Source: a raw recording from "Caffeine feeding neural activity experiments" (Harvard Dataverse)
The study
Five starved, tethered female Drosophila were imaged in 4-min trials before, during and after drinking sucrose alone (one fly), or sucrose with 8 mg/ml (one) or 40 mg/ml caffeine (three). Trials of one fly are repeated measures; controls are pre-feeding trials and the sucrose-only fly.

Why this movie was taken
It is the feeding trial of high-caffeine fly 3, starved 21-23 h. The treadmill ball is lowered and a glass needle offers 40 mg/ml caffeine + 8 mg/ml sucrose; ingestion times are not logged. Top left: two-photon cross-section of the cervical connective (axons between brain and nerve cord), dorsal up (inferred), giant fibres at the dorsal midline; pan-neuronal GCaMP6f green (calcium), tdTomato magenta (anatomy); not motion-corrected. Top right: motion-corrected GCaMP dF/F, black 0 or less, blue 40%, red 100%, orange 200%, yellow 300%, white 400% or more; F0 from this trial's dim frames; residual motion can mimic signal, mainly at edges. Bottom: synchronised side camera, head right, time-averaged, so moving parts blur. 243 frames, 0.986 s each, 0-239.5 s; 0.48 µm/px across, about 0.5 vertically (inferred); side-view scale unknown.

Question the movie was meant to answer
Does calcium activity in the connective change during the feeding trial, where and when, and how does it relate to the fly's visible behaviour?

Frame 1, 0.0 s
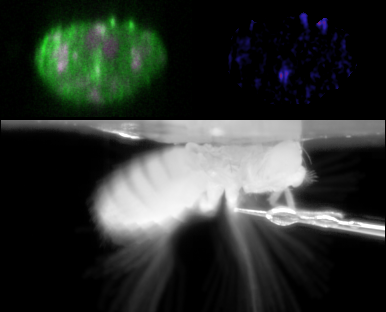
The cervical connective is the fly's neck cable: descending axons carry brain commands to the leg and wing circuits of the nerve cord, and ascending axons report back the state of the body. GCaMP6f fluorescence rises when spiking lets calcium into these axons, while tdTomato marks their anatomy. The paired large, GCaMP-poor profiles near the dorsal midline are probably the giant fibres, which drive escape. The trial tests whether drinking caffeine with sucrose alters this traffic. Caffeine blocks adenosine receptors and, at high doses, can release calcium from internal stores, so a later rise need not mean spiking alone; hunger, taste, swallowing and movement could also contribute.

At the start, most of the connective sits near its low-fluorescence baseline. Modest rises, mostly well below 100%, mark two dorsal spots and a patch ventral to the giant fibres, with weaker signal along one lateral side; the dorsal-edge spots could partly be residual motion. The fly is already active: without the ball its legs sweep through the air, blurring into fans, so some of these axons may carry leg commands or feedback. The droplet-bearing needle lies beneath the head, and thin appendages, either mouthparts or forelegs, reach toward it, but ingestion cannot be confirmed.

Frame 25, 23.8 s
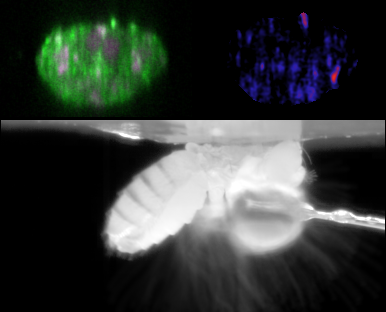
The fly alternates between bouts of leg movement and quiet posture, but its dorsal axons fire mostly as the legs settle, not as they sweep. Hard sweeping in the first 3 s brings only a near-midline dorsal group to about 100%. As the middle and hind legs come to rest at 4-5 s, dorsal groups on both sides and the near-midline group peak near 300%, with weaker foci at both dorsolateral margins. A second burst, about 150%, comes at 9.9 s while most legs hold still, whereas the sweeping at 10.9 and 12.9 s carries little. Smaller returns reach about 100% at 11.9 and 15.8 s; around 8 s and 20 s most of the connective quiets. Raw GCaMP more than doubles at these spots at 5 s while tdTomato rises far less, so this is largely calcium. Foreleg or mouthpart action, or a brief change of state, could drive it; overall leg effort does not.

By 23.8 s a much larger drop covers the forelegs and the underside of the head, the legs thrash and the abdomen bends down. GCaMP is now modestly raised across the ventral connective, with a stronger ventrolateral focus and one dorsal spot. Wetting, taste or struggling could drive this, and tissue motion may add to it. Swallowing is not visible, and a caffeine effect cannot be inferred.

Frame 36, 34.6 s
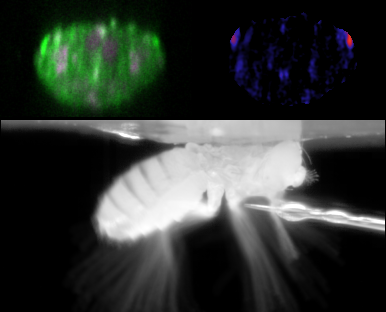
Activity moves within the connective as the fly loses contact with the drop. While the drop is held against the forelegs and head, the modest ventral rise persists; its ventrolateral focus switches sides by 25.7 s. The drop shrinks at 29.7 s and is nearly gone a second later, probably withdrawn into the needle, since a fly could hardly swallow that much so quickly. Ventral signal and the dorsal spot then fade while several legs keep sweeping, which favours wetting or taste over leg effort alone, though the overlap is only in time.

Meanwhile a pair of dorsolateral axon groups rises, faintly on one side by 27.7 s and on both sides from 30.7 s, reaching about 100% or more on the stronger side. Raw GCaMP brightens there too, supporting calcium, although residual edge motion may contribute. Their mirror symmetry suggests matched left and right axons. By 34.6 s the abdomen has lifted, so they may carry postural commands or feedback. Ingestion remains unconfirmed.

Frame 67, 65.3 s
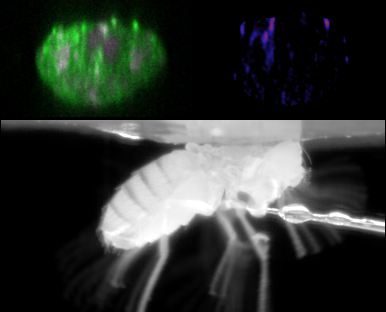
The dorsolateral pair cycles on and off together, reaching about 150% at 39.6 s, falling to background at 44.5 s and returning to 140-180% at 48.5-49.5 s. Raw GCaMP about doubles at the same spots; tdTomato rises there too, by less than half as much, so the signals are largely calcium with some tissue motion. The pair does not simply follow leg effort: it is strong while the near-side middle and hind legs are almost still at 49.5 s, yet absent during sweeping at 44.5 s. It also drops out there with the abdomen still lifted, so posture alone is not enough; a brief action or change of state may recruit these axons.

A second large drop engulfs the forelegs and lower head by 55.4 s. The pair is silent, the abdomen sits lower and modest ventral activity returns, fading as the drop shrinks. Similar ventral rises at 39.6-44.5 s without a drop weaken my wetting-or-taste reading. By 65.3 s fluid clings beneath the head, several legs settle, and activity shifts to a one-sided dorsal group plus a few dorsal spots, perhaps a lateralised movement signal. Swallowing remains unseen.

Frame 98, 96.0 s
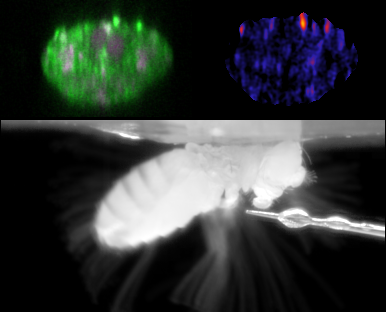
The connective switches between strong dorsal bursts, near-silence and a broad, weak rise, and the fly makes its clearest feeding attempt. From 67.3 to 71.3 s a bilateral pair of dorsal groups, with the near-midline group, surges to about 200-350% while most legs hang still. These axons lie nearer the dorsal edge than the dorsolateral pair, which stays silent, so they are a separate population. Raw GCaMP about triples there and tdTomato changes far less, supporting calcium. The lobed labellum projects below the head, first at the needle, then free of it, so proboscis or postural control is possible.

A new drop appears by 84.1 s, and at 91.0-93.0 s the extended proboscis dips into it as the drop shrinks and most legs settle. This is the best feeding candidate so far, and the connective stays near baseline, although fluid withdrawal could also shrink the drop. At 94.0 s the labellum leaves the fluid, the legs restart and the dorsal groups burst again, near 200%. They fire around but not during immersion, perhaps at release or a change of state. By 96.0 s the near-midline group exceeds 200%, with weak signal spread widely during hard sweeping. A similar spread accompanied sweeping at 81.2 s but not at 75.2 s; no sustained caffeine effect is evident.

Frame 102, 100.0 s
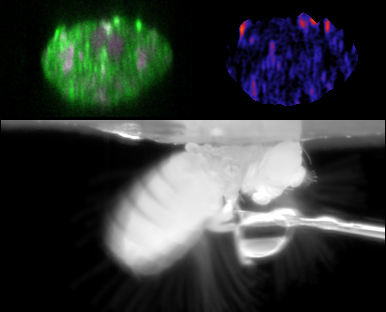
The fly now meets the new drop mainly with its legs, not its mouth, and activity shifts within an already active connective. By 98.0 s the drop hangs in reach and a foreleg crosses it, while the labellum still protrudes separately above. By 100.0 s the drop clings to a folded leg while a gap separates it from the mouthparts, so swallowing is unlikely at that moment. The near-midline dorsal axons fade from over 200% to about 100% although legs keep sweeping, so they do not simply encode leg effort.

The bilateral dorsal groups dip at 98.0 s, then recover on both sides to above 100% at 100.0 s; the dorsolateral pair stays silent. Modest ventral foci appear as the drop touches the leg and the abdomen swings down, much as at 23.8 s. Taste or touch feedback, or abdominal control, could drive them, though edge signals may include tissue motion. Widespread weak activity persists, so contact between the drop and the legs does not quiet the connective.

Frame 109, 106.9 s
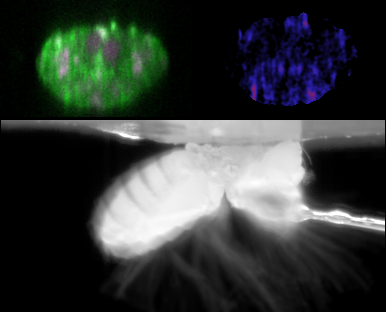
The drop now wets the mouthparts and lower head, and activity shifts from dorsal to ventral axons. As fluid bridges the gap at 100.9 s, the bilateral dorsal foci vanish within one frame and dim in raw GCaMP. GCaMP6f decays fast enough for this to mean firing stopped, although tissue motion could contribute. These axons were also quiet with fluid on the head at 55.4 s and the proboscis in the drop at 91.0 s, yet they burst at 67-68 s with the labellum at the needle. Head contact may therefore suppress the actions they serve, but it is not a reliable brake.

Weak activity then favours the ventral half, with recurring foci at both ventrolateral margins, about 50-70%, and small dorsal spots that flicker. The ventral pattern persists whether the hind legs hold nearly still, at 102.9 and 105.9 s, or sweep, and while the abdomen lifts. That argues against my abdominal-lowering idea and again favours taste or touch, perhaps relayed by ascending leg axons. By 106.9 s the fluid is flatter; swallowing, spreading or withdrawal could explain this.

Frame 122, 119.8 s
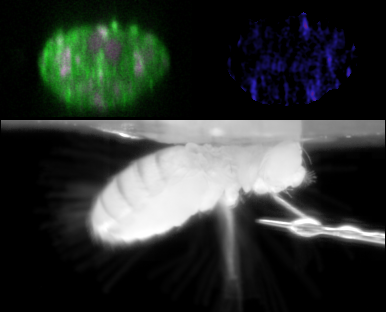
The connective changes over as the fluid leaves the head: the ventral axons quiet and the dorsolateral pair restarts. Most of the drop is gone by 108.9 s, probably withdrawn, though some could have been swallowed. The pair reaches about 100% on both sides by 109.9 s and about 150% on its stronger side by 112.8 s, while the near-side middle leg comes almost to rest. Raw GCaMP rises at the same spots, but the connective also shifts a few micrometres sideways at 110-112 s, so motion adds to the signal. By 115.8 s the pair is silent again with no drop on the head, so removal of fluid does not hold it on; these axons probably serve a brief action or state.

As the pair fades, a dorsal midline group beside the giant fibres rises to about 60-75% at 113.8-116.8 s. Raw GCaMP brightens there by more than half with little change in tdTomato, so this is probably calcium.

By 117.8 s several legs sweep and weak ventral signal returns, with faint ventrolateral foci at 119.8 s. A thin appendage now rests on the needle; similar ones swung past it earlier, so it is probably a foreleg. Leg touch, taste or movement could drive the ventral signal without the head being wetted.

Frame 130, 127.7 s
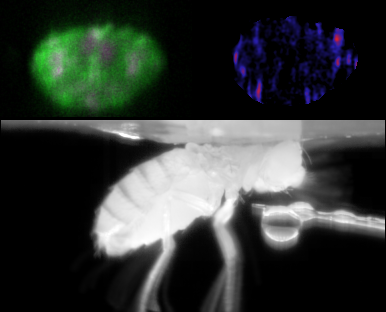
The connective quiets as the fly's legs slow, then focal activity returns around its margins as a new drop is offered. Hard sweeping of several legs at 120.7 s brings only weak, scattered GCaMP signal, again showing that leg vigour does not set its size. By 124.7 s the near-side middle and hind legs are almost still and the connective is close to silent, although the forelegs still move.

By 126.7 s the drop hangs below the head and foci near 100% light up in a dorsolateral group on one side, laterally and ventrolaterally on the other, and briefly in a dorsal spot. They largely persist at 127.7 s as the legs settle again. A clear gap separates drop and mouthparts, so swallowing is unlikely and head contact cannot explain the ventral signal; a foreleg touch, smell or sight of the drop could. The connective is displaced and blurred at 127.7 s, so some edge foci may be residual motion. The strong dorsolateral response is one-sided, unlike the earlier pair.

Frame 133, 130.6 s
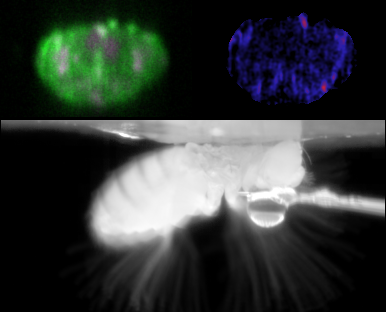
The fly goes from near-stillness to a whole-body struggle as the needle is raised to its head, and the connective first quiets, then rises weakly. The one-sided dorsolateral focus and most other lateral foci fade by 128.7 s, while a gap still separates the fluid from the mouthparts, so head contact did not silence them. They go as the connective comes back into focus, so some were probably residual motion; a ventrolateral focus outlasts them and may be real calcium.

At 129.6 s some legs sweep hard and the needle reaches the head, yet activity is close to baseline. By 130.6 s the needle presses against the mouthparts, the legs thrash and the abdomen moves. Weak signal now spreads over ventral and lateral axons, with a dorsal spot and an opposite-side ventrolateral focus near 100%. Touch, taste or arousal could recruit them, with tissue motion contributing. The hanging drop has not clearly shrunk, so ingestion remains unproven.

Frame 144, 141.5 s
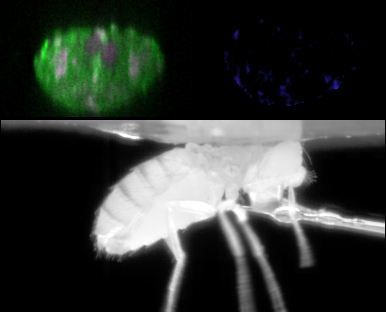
The fly first stills with the needle and drop against its mouthparts, struggles again as fluid smears over its forelegs, then holds almost still a second time, and its connective is quiet in both pauses. At 132.6-133.6 s most legs stop and signal falls near baseline; it stays low at 134.6 s despite renewed hard sweeping. Fluid then spreads across the forelegs and, by 137.6 s, the lower head. A dorsal-edge focus flashes to about 200% in that frame, with dorsolateral foci of about 70-110% on both sides. tdTomato jumps by about half at the dorsal-edge focus, so that flash is probably tissue motion. The dorsolateral rise is partly calcium, because raw GCaMP exceeds the tdTomato change on the stronger side. It weakens my idea that head contact suppresses dorsal axons, but only slightly.

By 139.5 s one dorsal spot remains, and the hanging drop is gone: spread, withdrawn or swallowed. At 141.5 s a pale column, either extended proboscis or fluid, bridges head and needle while the legs settle. This is a feeding candidate, but stillness alone could explain the quiet, as at 124.7 s. No sustained caffeine-like rise appears.

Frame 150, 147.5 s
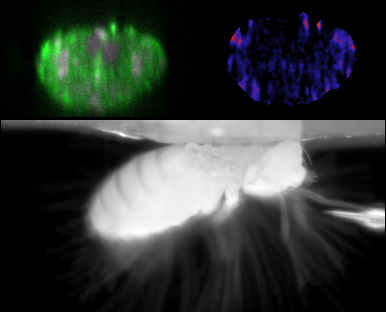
The fly breaks from feeding-like stillness into a whole-body leg struggle, and the connective rises with it. The pale column detaches by 142.5 s, leaving a lobed bulge under the head that shrinks over the next second or two as the needle pulls away. This fits a folding proboscis, strengthening the feeding candidate, though clinging fluid remains possible and swallowing is unproven.

The connective stays nearly silent through 143.5 s, apart from a small ventrolateral focus. Legs start moving at 144.5 s with faint signal. By 145.5 s several legs sweep, the abdomen lifts and weak activity spreads widely. By 147.5 s, foci near 100% or more mark dorsal spots and both lateral margins. Raw GCaMP brightens dorsally and dorsolaterally, supporting calcium, though edge motion may add to it.

Losing food or foothold probably triggers the struggle, recruiting leg commands and feedback. This onset tracks movement, so it does not require caffeine; persistence once the legs settle would be more informative.

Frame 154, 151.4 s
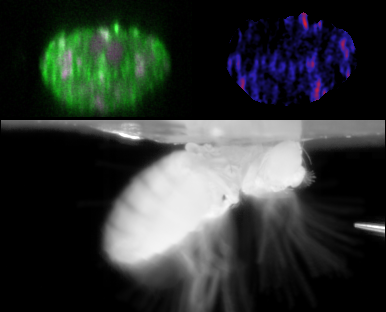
The fly stays in its struggle after the needle pulls away, but changes posture: the abdomen bends down and is held there, while activity in the connective shifts from dorsolateral to more ventral axons. The abdomen starts down at 148.5 s, swings fastest around 149.4 s and then holds. Signal first dips at 148.5 s, and the dorsolateral foci on one side are lost. From 149.4 s a weak band spreads across the middle of the connective, and by 150.4-151.4 s foci approaching 100% mark both ventrolateral margins, one lateral side and a dorsal spot.

No drop touches the fly here, so wetting or taste is not needed for ventral activity. Together with the bends at 23.8 s and 100.0 s, this revives abdominal control or feedback as one contributor, although ventral signal also occurred with the abdomen lifted. Raw GCaMP rises at both ventrolateral margins, by about 35% on one side and 70% on the other relative to resting frames, while tdTomato changes far less, so these foci are mainly calcium. With the legs still sweeping, a caffeine effect cannot be separated from movement.

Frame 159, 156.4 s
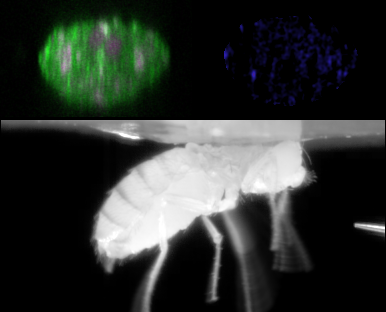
The fly's struggle winds down, and its connective falls from ventral and dorsal activity to near-silence, with the abdomen relaxing before the legs. At 152.4 s the abdomen swings through a wide arc while a dorsal spot and a ventrolateral focus hold at about 100% or slightly more. By 153.4 s it has lifted and these foci are shrinking, and at 154.4 s only weak signal remains although several legs still sweep. That order favours abdominal bending, or a motor state that includes it, over leg effort as a driver of the activity. The dorsal spot also dims in raw GCaMP, supporting a real fall in calcium, though slight tissue motion may contribute.

The near-side middle and hind legs are almost still by 156.4 s, while the forelegs still swing and only scattered weak signal remains. The rise did not outlast the struggle, so these axons show no sustained caffeine-like elevation here, although ingestion, dose and delay to any effect are unknown.

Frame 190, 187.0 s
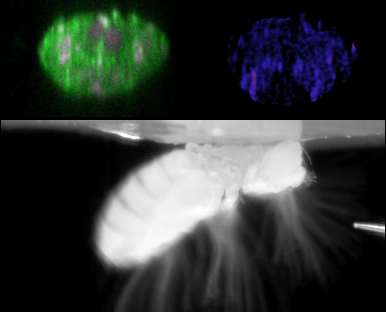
The fly passes from near-rest into continuous struggling, and a weak, broad signal returns to its connective with no food in reach. Legs begin to stir at 158.3 s and sweep in every frame from 159.3 s, when mean dF/F across the connective jumps from about 5% to 14% within a second. The first foci are lateral and one-sided, near 90%; a dorsal spot exceeds 100% at 161.3 s, matching a bright raw GCaMP spot, and returns only weakly at 182.1 s. Both ventrolateral margins then stay raised at about 40-60% through 187.0 s and never fall back to rest.

These foci hold without a deep abdominal bend, so bending is not required; sustained leg commands and feedback, or an aroused state, fit better. The signal also outlasts a partial settling of the near-side legs at 177.2 s, though other legs still swing, unlike the quiet at 156.4 s when most were still. Just before this rise, at 155.4-159.3 s, the connective itself moved about 7 µm dorsally and stayed there. Its tdTomato pattern is otherwise preserved, but a small change in the axon segment imaged could contribute.

Hunger, frustrated feeding or caffeine could all sustain this state. Continued movement and unproven ingestion prevent attributing it to caffeine.

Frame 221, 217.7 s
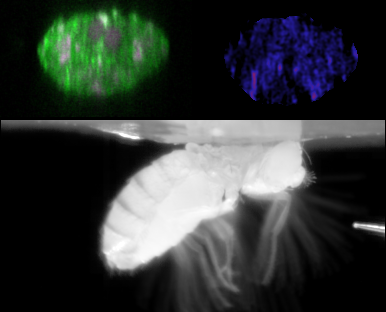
The connective holds a weak, tonic elevation that grows slowly while the legs keep moving. Both ventrolateral margins stay raised throughout, strongest at 199.9-200.9 s at roughly 65-85%, one side usually leading. Raw GCaMP at these sites is about half as bright again as in resting frames, while tdTomato there differs by only about 5%, so a slow tissue or focus shift cannot explain most of it. Tonic or repeated firing of matched left and right axons is the likeliest cause.

The near-side legs steady at times, as at 207.8 and 217.7 s, without a matching fall in signal, but some legs always swing, so the fly never truly rests. Continuous struggle therefore remains a sufficient explanation, with arousal or posture as alternatives. The sudden thinning of the signal at 201.9 s, during hard sweeping, coincides with a 7% dip in tdTomato, so it is probably optical rather than a lull. Small dorsal spots instead flare briefly, at 191-192 and 197.9 s, as short firing bursts would.

Caffeine-driven calcium release or disinhibition could also hold the ventrolateral signal up. The elevation is modest and ingestion unproven, so caffeine is possible but not shown.

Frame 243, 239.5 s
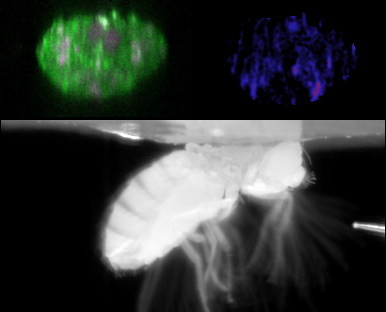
The connective ends the trial with its weak elevation still present and slightly stronger, while the fly keeps struggling with no food in reach. Mean dF/F averages about 15% after 220 s, against 11% at 160-180 s, although leg movement has not increased. The abrupt thinning at 225.6, 232.6 and 239.5 s comes with matching dips in tdTomato, so these are mostly changes of focus or position rather than axons falling silent. Both ventrolateral margins stay raised through them, so my tonic-firing reading stands. A dorsal spot near 70-80% at 219.7-221.7 and 228.6 s is brief.

At 237.5 s the fly probably excretes: a round translucent droplet appears beside the abdomen tip as the abdomen swings, and is gone a second later. The frames around it carry some of the strongest late signal, including both ventrolateral margins and one lateral group, so abdominal or gut-related commands and feedback may add to the struggle.

Over the trial, the connective shows brief, shifting dorsal activity and a sustained, modest ventral rise that begins with the final struggle. Relative to tdTomato it is no greater than in the struggle at 147-153 s. With movement continuous and ingestion unproven, caffeine is neither shown nor ruled out.

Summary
The cervical connective carries descending commands from the brain to leg, wing and abdominal circuits, and ascending feedback to the brain. GCaMP6f reports calcium entering these axons, mainly when they fire. In this hungry fly, small dorsal axon groups switched on and off over seconds, and ventral axons rose more weakly with movement.

Two bilateral dorsal populations took turns. One, near the dorsal edge, burst to about 300% at 4-5 s, as the legs came to rest, again at 9.9 s, to 200-350% at 67-71 s with the labellum out, and to about 200% at 94 s as the proboscis left a drop. The other, dorsolateral, cycled at 31-50 s and returned at 110-113 s. The connective was nearly silent when the fly held still at 124.7, 141.5 and 156.4 s, and while the proboscis was in the drop at 91-93 s. From 159 s the fly struggled without rest and both ventrolateral margins stayed raised to the end. It probably excreted at 237.5 s.

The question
Partly. Calcium activity clearly changes, as brief dorsal bursts and longer ventral rises, both matched in raw GCaMP with much smaller tdTomato changes. Ventral activity tends to follow movement, whereas the dorsal populations do not track leg effort. Hard sweeping can bring little signal (120.7 and 134.6 s), and drop contact had no consistent effect.

The late elevation is modest but sustained and slowly growing. Relative to tdTomato it is no higher than in the struggle at 147-153 s, and the fly never rests, so it does not show a caffeine effect. Its dips are mostly optical. Swallowing is unproven; the best candidates are 91-93 and about 141 s. The same fly's unfed trial shows both dorsal populations too, so they need neither food nor caffeine.

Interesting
1. The dorsal-edge and dorsolateral populations each fire together on both sides, but hardly ever with each other. The dorsal-edge bursts often come when most legs are still, twice with the labellum extended. I am confident of the separation and unsure of the roles. Proboscis-extension ascending neurons are known (PMC10076225), but nothing here identifies them. Targeted lines with mouthpart tracking, then silencing, would test it.

2. Connective activity fell as the abdomen relaxed, while several legs still swept (152.4-154.4 s), and rose around the probable excretion. Some axons may carry abdominal commands or feedback. My confidence is low to moderate, because ventral foci also occurred without bending. Tracking abdominal angle and moving the abdomen passively would separate these.

3. The ventrolateral elevation persisted for 80 s without food in reach. Continuous struggle, arousal or caffeine could hold it up; a 7 µm shift of the connective just before may contribute. I am fairly confident it is real and unsure of its cause. Dyed food, rest periods after feeding and matched sucrose-only flies would help.

